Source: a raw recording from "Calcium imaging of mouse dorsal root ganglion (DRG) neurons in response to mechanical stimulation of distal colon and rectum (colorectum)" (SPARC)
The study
The authors keep the mouse colorectum connected to its ganglia ex vivo, stimulate it by distension, mucosal shear and chemicals, and record which DRG neurons respond and where they lie.

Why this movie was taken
It is one of many recordings made to survey responses across ganglia, mice and stimuli, not chosen for what it shows. It is the L6 ganglion of a male mouse, 25.8 weeks, zymosan group. The file name indicates mucosal shear (fluid flow along the colorectal lining); onset times are not recorded. VGLUT2 sensory neurons express GCaMP6f (brighter when calcium rises); only a small share of a ganglion's neurons serve the colon. Widefield. Top: fluorescence as deposited, reduced in size. Bottom: the same field, aligned, showing each spot's rise over its baseline relative to its surroundings (black none, white 6%), lightly smoothed; it hides field-wide changes, and focus shifts, movement or debris can light it up. Rings or crescents there are probably dust. 175 frames, 0 to 34.8 s, one in 12 kept, so brief events can be missed. The scale is not recorded, and the record's frame rate does not fit this file. "Lyr3" is unexplained.

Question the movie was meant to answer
Do any neurons in this ganglion change calcium during mucosal shear of the colorectum, and if so which, where and when?

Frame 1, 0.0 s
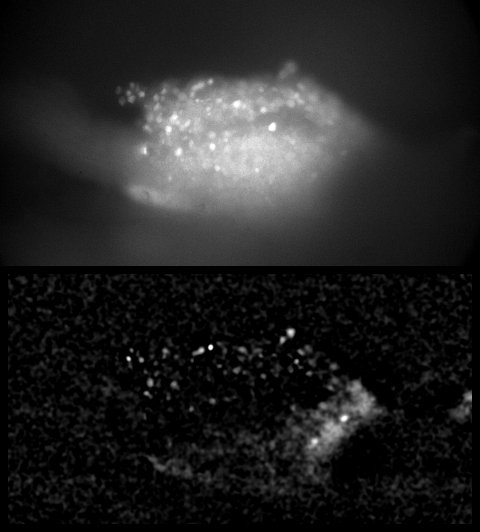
This is an L6 dorsal root ganglion, packed with the cell bodies of sensory neurons and tapering into nerve or root at its ends. Each neuron sends one axon branch to the periphery, for a few of them to the colorectum, mostly through the pelvic nerve, and another to the spinal cord. Flow along the mucosa should deform afferent endings there and open mechanosensitive channels; spikes reaching the soma then open voltage-gated calcium channels, and GCaMP6f brightens within a fraction of a second and fades more slowly. In other work, intracolonic zymosan sensitises colorectal afferents, so this ganglion may be more excitable than a naive one.

Many round somata already glow individually, mainly toward one end and along one margin, while deeper neurons blur into a haze. Steady brightness cannot separate strong expression from high resting calcium or injury. Relative to baseline, many small somata along that margin are slightly raised, as is a broad band at the opposite tapering end with two brighter, soma-sized spots. Those two could be neurons with calcium still elevated, but the diffuse band more likely reflects a small difference in focus or tissue position. No shear response can be assigned yet; the decay or persistence of these signals will help.

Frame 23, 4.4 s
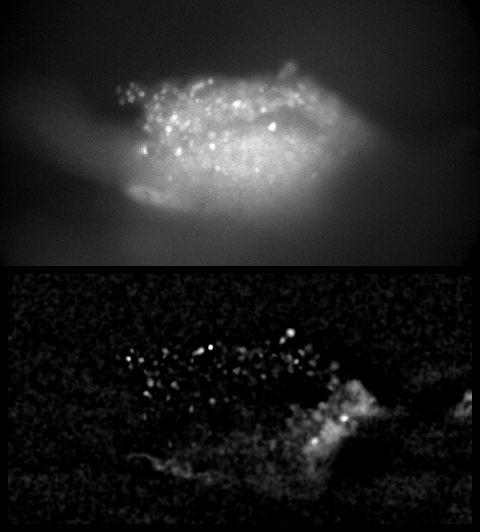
No neuron shows a clear new calcium rise over these 4.4 s, so any shear response is absent so far, too small to see, or brief enough to fall between the kept frames. The same small somata along the margin stay raised at nearly the same strength, as do the two spots in the tapering end. After a short burst, GCaMP6f would be expected to lose much of its signal in this time, so these cells are not showing the tail of one discharge just before the recording. Steady firing could hold calcium up in a few neurons, but dozens of neighbours keeping a fixed level together fits better with a slight difference in focus or tissue position from the baseline.

The ganglion itself is very quiet: its somata stay in place and equally sharp throughout, with no sign of a pull from the attached nerve or gut. The band at the tapering end and the thin outline along the opposite margin follow tissue edges rather than individual somata, so they belong to this resting position. The two spots remain ambiguous, since they sit inside that band.

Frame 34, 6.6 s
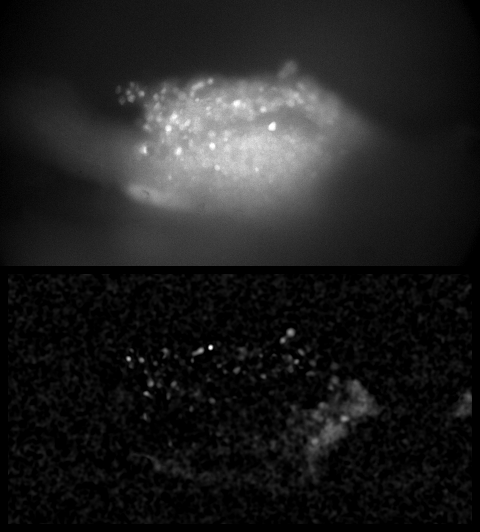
The ganglion starts to quiver at about 5.6 s and by 6.6 s is pulled slightly out of the sharply focused position it held in the opening seconds; no neuron shows a new calcium rise. The raised signals first falter with the quiver and then fall steeply after about 6.2 s. By 6.6 s the small somata along the margin, the band at the tapering end and the thin outline along the opposite margin have all weakened together, and the somata have lost a little sharpness. The dark flank beside the band also fades, so rises and falls shrink at once, as expected when the whole tissue moves. Calcium clearance would instead dim active somata individually and leave tissue edges alone.

The two soma-sized spots now barely stand out from the band. Their loss in step with it makes movement the simpler cause. The change from stillness to continuous quivering is what fluid starting to flow through the attached gut would probably produce. Two other shear recordings of this ganglion also start to quiver after about 4 s, with neurons switching on at 5-6 s, whereas a distension recording stays still. This is therefore a likely, though unrecorded, time for shear onset.

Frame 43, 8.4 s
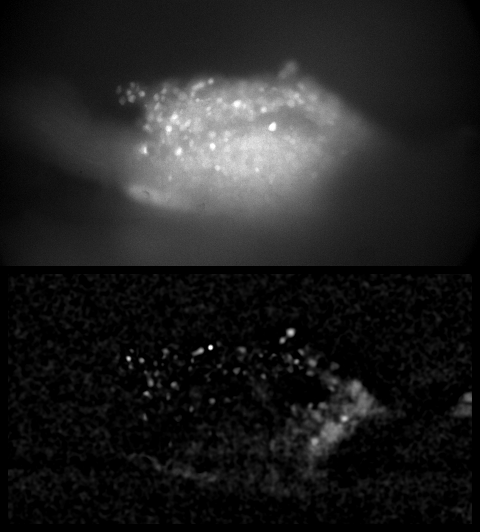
One small neuron at the inner edge of the tapering-end band starts to raise its calcium, while the quivering ganglion returns most of the way to its resting position. After a low point near 6.8 s, the band, the small somata along the nearby margin and the paired spots on the tissue tag all strengthen together, and the somata sharpen again. Such a joint recovery fits refocusing rather than firing. Meanwhile a patch between the margin and the band darkens, so the tissue has not come back to exactly the same tilt.

The neuron at the band's inner edge behaves differently. It is not distinct before about 7.6 s, although its neighbours were visible, and it stands out faintly by 8.4 s, gaining roughly 5% more than they do. Flow over the mucosa could have driven it, since the same spot holds a neuron that switches on during two other shear recordings of this ganglion. The change is still small, and uneven focus could add to it. The two soma-sized spots in the band return in step with the band, so motion explains them.

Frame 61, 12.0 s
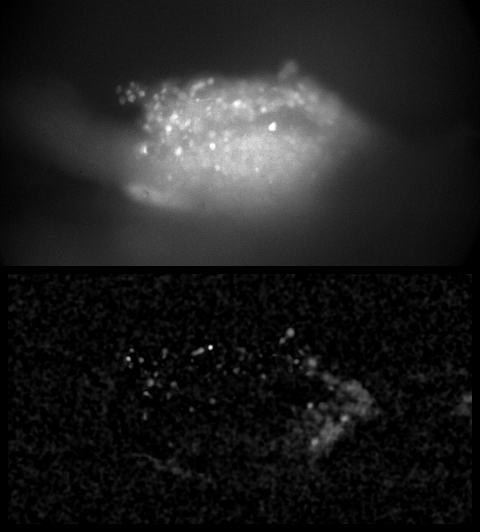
Two neurons probably raise their calcium while the ganglion quivers close to its resting position. The small soma at the tapering band's inner edge climbs to a peak at about 10.0-10.2 s, nearly 10% above its level at 7 s relative to its neighbours, and then declines slowly. At 12.0 s the neighbours are back at the brightness they had at 7 s, but this soma is still about 5% above it, so tissue position alone does not explain the rise. The slow climb and decline would fit sustained firing, and the probable onset of flow a few seconds earlier makes a shear response plausible.

A second small neuron, just inside the bright marginal soma, brightens briefly at 9.8-10.2 s and is gone by about 10.6 s. The bright soma beside it does not follow this course, and so fast a rise and fall is what GCaMP6f would show after a brief burst of spikes.

From about 11.4 s the ganglion starts to leave its resting position again. The band, the marginal somata, the paired spots on the tissue tag and the patch beyond the ganglion all weaken together, and the two soma-sized spots in the band fade with them, as movement predicts.

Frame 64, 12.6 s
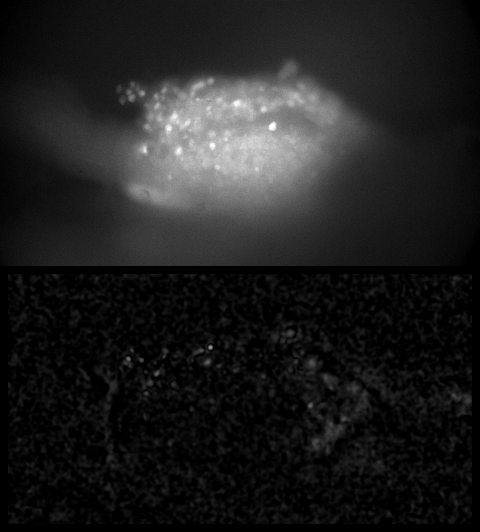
One small neuron just inside the bright marginal soma raises its calcium again while the ganglion moves farther from its resting position. Its soma-sized spot is absent at 12.0 s, faint at 12.4 s and clear at 12.6 s, in the same place as the brief rise at 10.0 s. The bright marginal soma next to it is dimming over the same interval, so loss of focus cannot have produced the spot. Another brief burst of spikes is the better explanation.

The tissue is probably shifting or tilting. From 12.2 s a new outline forms along the end opposite the taper, where the nerve or root joins. The tapering-end band and the tissue-tag spots fade, most sharply after 12.4 s, and the thin outline along the long margin disappears. Several somata near the tag break into rings and fragments, as expected when cells shift sideways or out of focus.

The soma at the band's inner edge dims with its surroundings but remains about 5% brighter than its neighbours, measured from 7 s. Its calcium has therefore probably not yet returned to rest.

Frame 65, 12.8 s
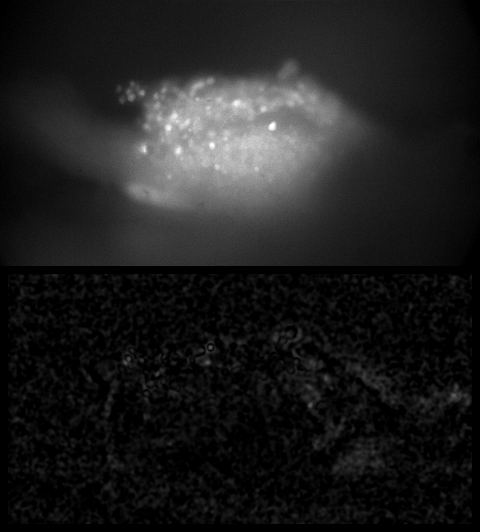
The ganglion moves faster in this 0.2 s step, and the small neuron just inside the bright marginal soma begins to lose its calcium signal. Its spot is slightly weaker than at 12.6 s but still separate. The ring that has formed beside it is the bright marginal soma itself going out of focus, so the ring is motion and the small spot is still best read as a fading transient.

The tapering-end band fades further, while a strip brightens just outside the taper's sloping edge, with a dark line on its inner side. This pairing is what an edge displaced outward or thrown slightly out of focus would give. A broad patch also appears in the haze beyond the opposite side of the taper, and the glow at the field border spreads inward. No distinct somata are visible in these places, so shifting tissue or scattered light explains them better than firing.

The tissue tag now breaks into crescents. The soma at the band's inner edge persists but dims together with its neighbours, giving no sign of a fresh calcium rise. Flow through the gut or a pull on the attached nerve could be moving the tissue; neither is visible here.

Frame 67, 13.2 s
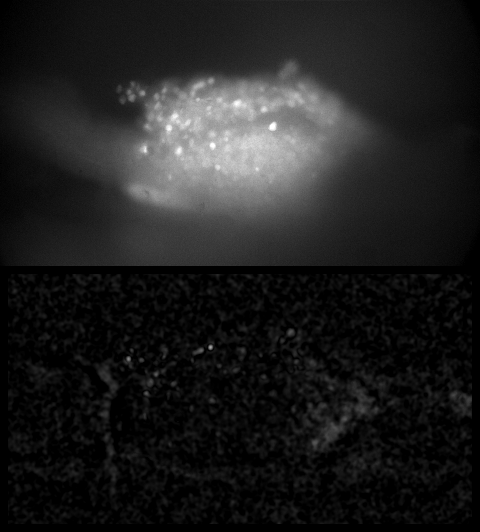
The ganglion is still moving, probably tilting or changing focus, and the small neuron just inside the bright marginal soma completes its brief calcium transient. Its spot weakens at 13.0 s and has almost gone by 13.2 s, about 0.6 s after its peak, a decay that suits GCaMP6f after a short burst. It fades while the marginal soma beside it sharpens, so the loss is not simply blur.

The strip outside the taper's sloping edge and the patch in the haze both fade by 13.2 s, while a wedge inside the taper brightens along its other edge. At the opposite end the outline strengthens, with a dark flank inside it. Brightening and darkening of both ends within 0.4 s fits the whole ganglion moving better than firing by particular neurons. The crescents in the tissue tag shrink to compact spots, and the ring of the marginal soma fills into a bright spot with a dark surround; several small somata nearby sharpen too, so they are probably coming into better focus.

The soma at the former band's inner edge no longer stands out. Its lead over its neighbours has fallen to about 2%, which could be calcium recovering or focus being lost.

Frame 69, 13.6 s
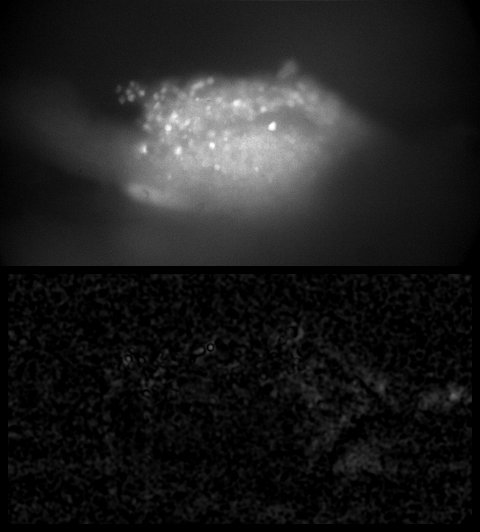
The ganglion swings back toward the position or focus it held at 12.8 s, and no neuron shows a calcium response. The strip outside the taper's sloping edge returns with its dark inner line, the haze patch beyond the opposite side reappears and the glow at the field border spreads inward, while the wedge inside the taper fades. These changes begin by 13.4 s; the outline at the opposite end lasts until then and is almost gone by 13.6 s. Such a near-repeat after 0.8 s suggests rocking, perhaps from bath or luminal flow or a pull through the nerve, though one repeat sets no rhythm and faster motion could be missed between kept frames.

The marginal spot, still bright at 13.4 s, becomes a ring around a weaker centre by 13.6 s, and the tag's compact spot becomes a crescent. The marginal spot thus changes with the motion, as at 12.8 s, which makes focus a better explanation than firing, although a small calcium rise could still be masked.

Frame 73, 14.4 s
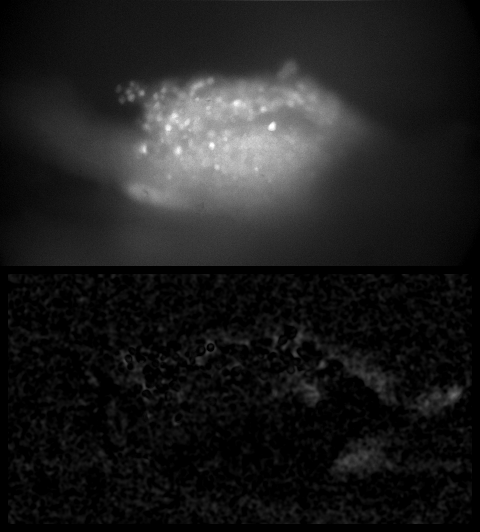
The ganglion moves past the position or focus it held at 12.8 s, and no neuron shows a convincing calcium rise. The strip outside the taper's sloping edge widens and brightens while the dark line inside it grows into a broad dark area; the haze patch and border glow strengthen too. Most of this happens between 13.8 and 14.2 s, then slows, as if the tissue were nearing the end of a swing. The near-repeat I saw at 13.6 s was therefore only a point passed on a larger excursion, which weakens the idea of regular rocking.

Many somata along the margin and in the tag become dark centres with brighter rims, including the marginal spot, so these cells are probably blurring or shifting. That would hide small calcium rises here. A patch wider than one soma and a small spot nearby, both inside the taper, become clearer from 14.0 s; they lie beside the darkened area and grow with it, so motion is likelier than firing unless they outlast it.

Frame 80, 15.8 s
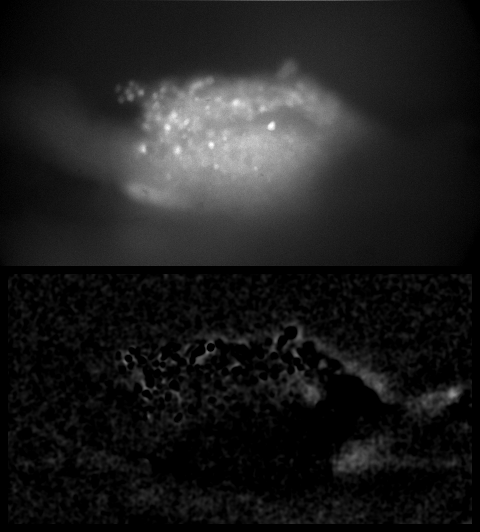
The ganglion keeps moving in the same direction, probably out of focus, and no neuron shows a convincing calcium rise. Dozens of sharply resolved somata along the margin and in the tag become solid dark discs while the gaps between them brighten, as expected when light from each soma spreads into its surroundings. A synchronous calcium fall in so many neurons is unlikely and would not brighten the gaps. The dark area inside the taper also spreads across the deeper, hazier half, while the strip outside the taper and the haze patch strengthen.

The change is modest until about 15.2 s and then accelerates, so the slowing I took at 14.4 s for the end of a swing was only a pause.

The patch and small spot inside the taper persist, but the darkening beside them has deepened too, so they remain untested. Small shear responses could be masked by defocus; the cause of the movement is still unknown.

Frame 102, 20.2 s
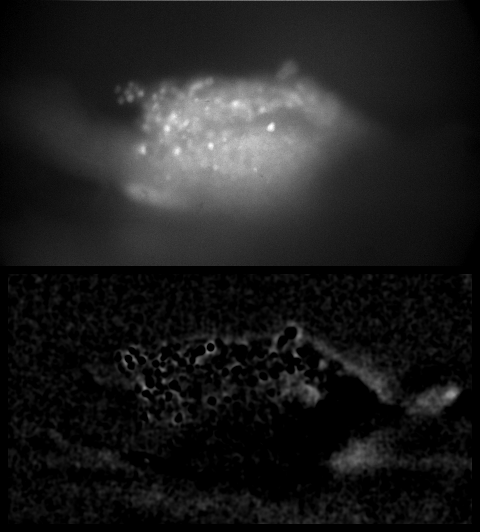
One small neuron just inside the bright marginal soma gives a brief calcium rise while the ganglion settles into a displaced, defocused position. Its spot appears at about 18.8 s, is strongest at 18.8-19.0 s and is gone by about 19.6 s, in the same place as the rises at 10.0 and 12.6 s. The marginal soma beside it stays a dark disc throughout, so a short burst of spikes explains the change better than motion, although the blur makes it small.

The fast movement seen just before 15.8 s gives way to slow creep with continued quivering. The strip outside the taper lengthens along the sloping edge until it reaches the tissue tag, and dark discs with bright rims become clearer among the deeper somata and in the small cluster beyond the opposite end. The brightest somata also sit a fraction of a soma's width farther from the taper in the direct view, which supports real displacement. The border glow elongates roughly in line with the taper's tip, so it may be light from the displaced nerve or root.

The patch and small spot inside the taper stay nearly steady for over 4 s. The displacement persists too, so sustained firing there cannot be ruled out.

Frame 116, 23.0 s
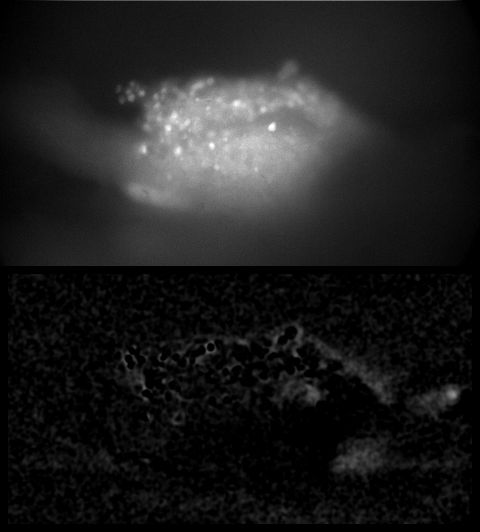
The ganglion begins to return toward its resting position, slowly until about 22.6 s and faster by 23.0 s, and no neuron shows a convincing calcium rise. The dark discs with bright rims fade among the deeper somata and at the end opposite the taper, but persist along the margin and in the tissue tag. In the direct view, the bright somata look slightly crisper and sit a little farther toward the taper. Partial refocusing with some sideways shift or tilt explains this better than calcium recovering in many neurons at once, since the strip outside the taper and the haze patch also weaken.

The small spot inside the taper fades along with these edges, as motion predicts. It lies close to where a neuron responds in two other shear recordings of this ganglion, however, so a blurred response there cannot be excluded. The wider patch dims only modestly, but the dark area beside it also remains, so sustained firing there is neither shown nor excluded. The border glow contracts to a compact spot outside the ganglion, which gives no evidence of a responding soma.

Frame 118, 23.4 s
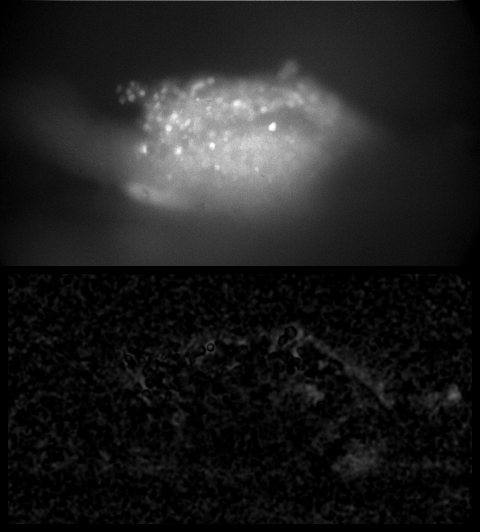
The ganglion moves quickly back toward its baseline position or focus, and no neuron shows a calcium rise. Within 0.4 s the large dark area inside the taper fills in almost completely, while the strip outside the taper, the haze patch and the border glow all weaken. Most dark discs among the marginal somata shrink or break into faint rims, with the clearest remnants in the tissue tag. Bright and dark signals shrinking together across the ganglion fit refocusing or realignment, whereas calcium clearance would not simultaneously restore the dark areas.

The wider patch inside the taper, which I left open at 23.0 s, now fades along with its dark neighbour. That makes motion its likelier source, although a weak remnant persists and needs a steadier ganglion to judge. The return is incomplete: the thin strip along the taper and the rims in the tag remain. As the motion artefact shrinks, no responding soma emerges from beneath it, but weak or brief shear responses could still be missed.

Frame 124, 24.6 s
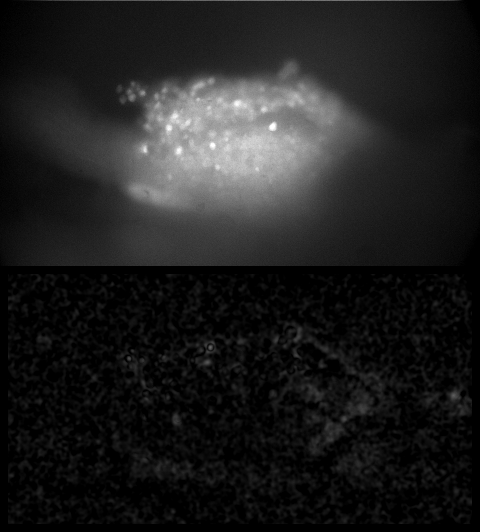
One small neuron beside the marginal ring begins a calcium rise at the end of this interval, while the ganglion pauses on its way back toward its resting position. A faint spot appears at 24.4-24.6 s exactly where the brief rises at 10.0, 12.6 and 18.8 s lay. The tissue changes most by about 24.0 s and little after that, so this spot emerges in a steady spell, which favours calcium over movement.

The strip outside the taper and the patch in the haze weaken, while a diffuse wedge appears inside the taper along its other edge. The same wedge was seen at 13.2 s on the outward movement, so the tissue is probably passing back through a similar tilt. Most dark discs in the tissue tag are now thin crescents, as refocusing somata would leave.

The wider patch inside the taper loses its compact shape and blends into the wedge's haze, weakening the case for sustained firing there. One already bright soma in the ganglion's interior stands out slightly, which a small misalignment of a bright cell could produce. With less blur, a strong response elsewhere along the margin should now be easier to see, but none appears.

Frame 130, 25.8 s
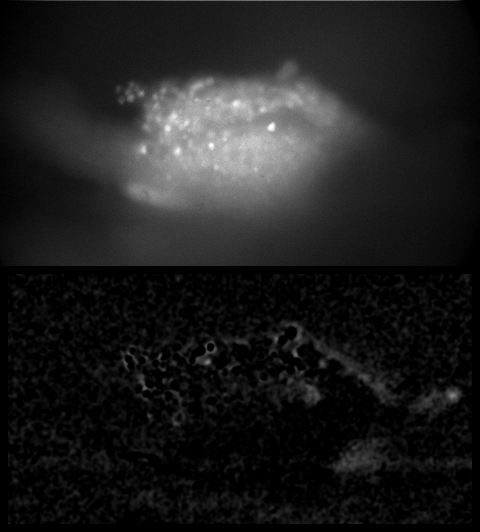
One small neuron just inside the marginal ring gives its clearest and longest calcium rise so far, mostly while the ganglion is steady. Its spot strengthens from 24.8 s to a peak at about 25.4 s, with a small dip between two maxima at 25.0 and 25.4 s in the direct fluorescence, and has started to fall by 25.8 s. Two bursts in quick succession, or one longer discharge, could produce this. The direct fluorescence of the cell rises by about 8%, while tissue movement until 25.4 s is as small as at rest, so motion is an unlikely source.

The ganglion then stops short of its resting position and swings outward again. The wedge inside the taper disappears, the strip outside it, the haze patch and the border glow return, and marginal somata become dark discs by 25.8 s. The return described at 24.6 s was therefore only a pause before a second excursion. Flow or a pull through the nerve could drive both excursions, but neither is visible here.

The wider patch inside the taper becomes compact again as its dark neighbour returns, which strengthens the case for motion over sustained firing.

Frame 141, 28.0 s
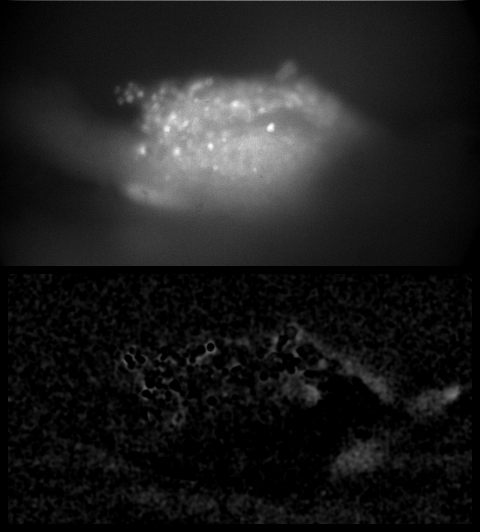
The small neuron beside the marginal ring produces a second large calcium transient within two seconds. Its soma-sized spot is weak at 26.2 s, brightens through 26.6 s to a peak at 26.8 s, fades by 27.2 s and is nearly gone by 28.0 s. The cell's direct fluorescence rises by about 10%, the largest rise it has shown so far. A brief burst of spikes reported by GCaMP6f would follow this course.

The ganglion is shaking strongly at the same time, with its focus changing from one kept frame to the next. The neuron's rise and fall is smooth and does not follow that alternation, and the marginal ring and most nearby dark discs stay much the same, so a calcium rise is much likelier than a return toward focus. Shear may have driven it, but the irregular spacing of this cell's transients gives no direct link to the stimulus.

The later deepening of the dark area and broadening of the strip outside the taper continue the outward excursion. The wider patch inside the taper persists with them, as motion predicts.

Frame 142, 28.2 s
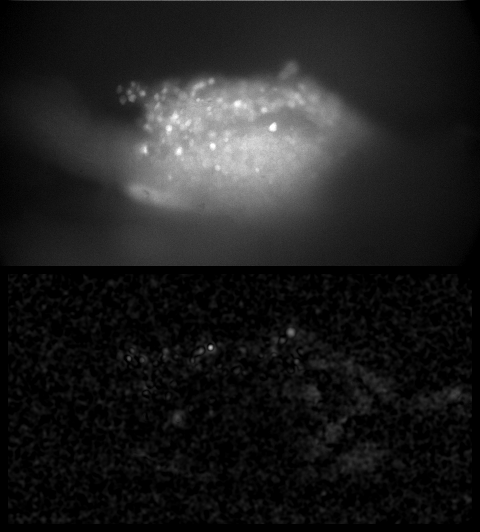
The ganglion snaps back most of the way to its resting position or focus within 0.2 s, ending the second excursion much faster than it built up, and no neuron shows a convincing calcium rise. In the direct view the somata sharpen and shift slightly toward the taper. The large dark area inside the taper fills in, nearly all the dark discs vanish, and the strip, haze patch and border glow fade to traces. Such an abrupt return suggests a sudden release of tension, probably as flow through the gut stops; two other shear recordings of this ganglion lose their neuronal responses at about this time. The stop itself is not recorded.

Soma-sized bright spots now stand out in the tissue tag, at the marginal ring and faintly in the ganglion's interior. The first two were rings or dark discs in the previous frame, so refocusing explains them better than simultaneous firing; fading over the next second or so while the tissue stays still would favour calcium. The small neuron that peaked at 26.8 s shows no clear new rise. The wider patch inside the taper has largely faded with the displacement, again favouring motion.

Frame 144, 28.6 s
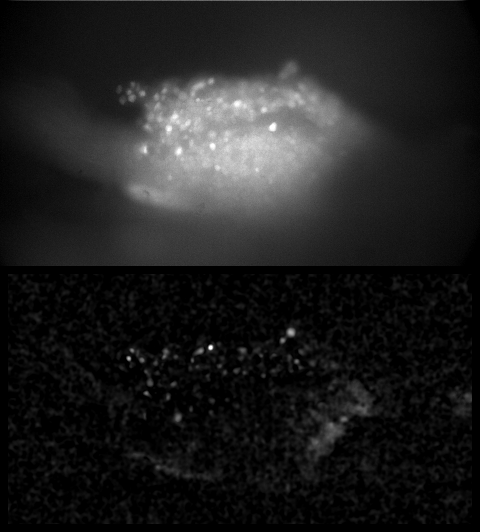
The ganglion completes its snap-back and comes to rest near the position or focus it held in the opening seconds, with no convincing calcium response. The quivering that began at about 5.6 s has stopped as well, which fits flow ending better than a lasting change in the tissue. Nearly all the change is over by 28.4 s, and little moves afterwards. Dozens of small somata along the margin brighten slightly together, the thin outline along the opposite margin returns, and a band with brighter patches forms again across the tapering end, while the last of the haze patch disappears. This combination resembles the opening pattern, and its return with the tissue's position strengthens the view that those early signals were focus or alignment rather than sustained firing.

The spots in the tissue tag, at the marginal soma and in the interior sharpen along with their neighbours instead of fading, which supports refocusing. The marginal soma is still the brightest, so a calcium rise added to that cell remains possible. The small neuron just inside it stays dark, although it should now be in good focus, so its calcium is at rest.

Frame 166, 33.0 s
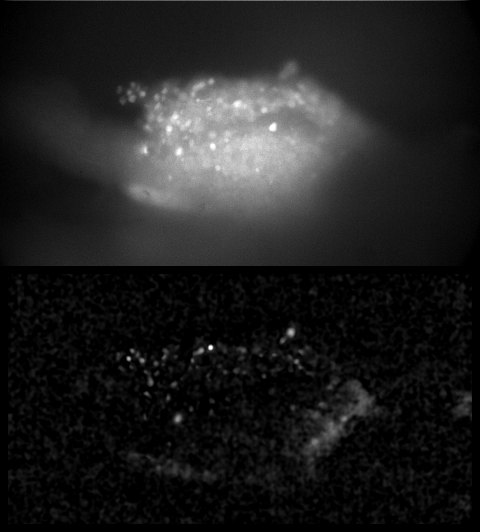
The ganglion rests almost still for 4.4 s, and no neuron shows a new calcium rise or a clear decay. This is the steadiest stretch since the opening seconds, so a strong, lasting response in the sharply focused marginal somata should have been visible. It does not exclude weak, brief or deep responses, and if flow did stop at the snap-back, this stretch is a recovery period rather than a test of shear.

The bright marginal soma and the larger spot in the tissue tag hold nearly constant. After a brief discharge at the snap-back, GCaMP6f should have faded substantially by now, so an added calcium rise in the marginal cell is unlikely; only sustained firing could still mimic this plateau. The interior spot instead strengthens slowly, by about a quarter, which could be slight creep of a very bright cell or a slow calcium rise. The small neuron that peaked at 26.8 s shows no further transient.

The band across the taper slowly becomes more continuous, while the outline along the opposite margin broadens. These gradual edge changes probably reflect slight residual creep or tilt, and the two soma-sized spots in the band persist without their own time course.

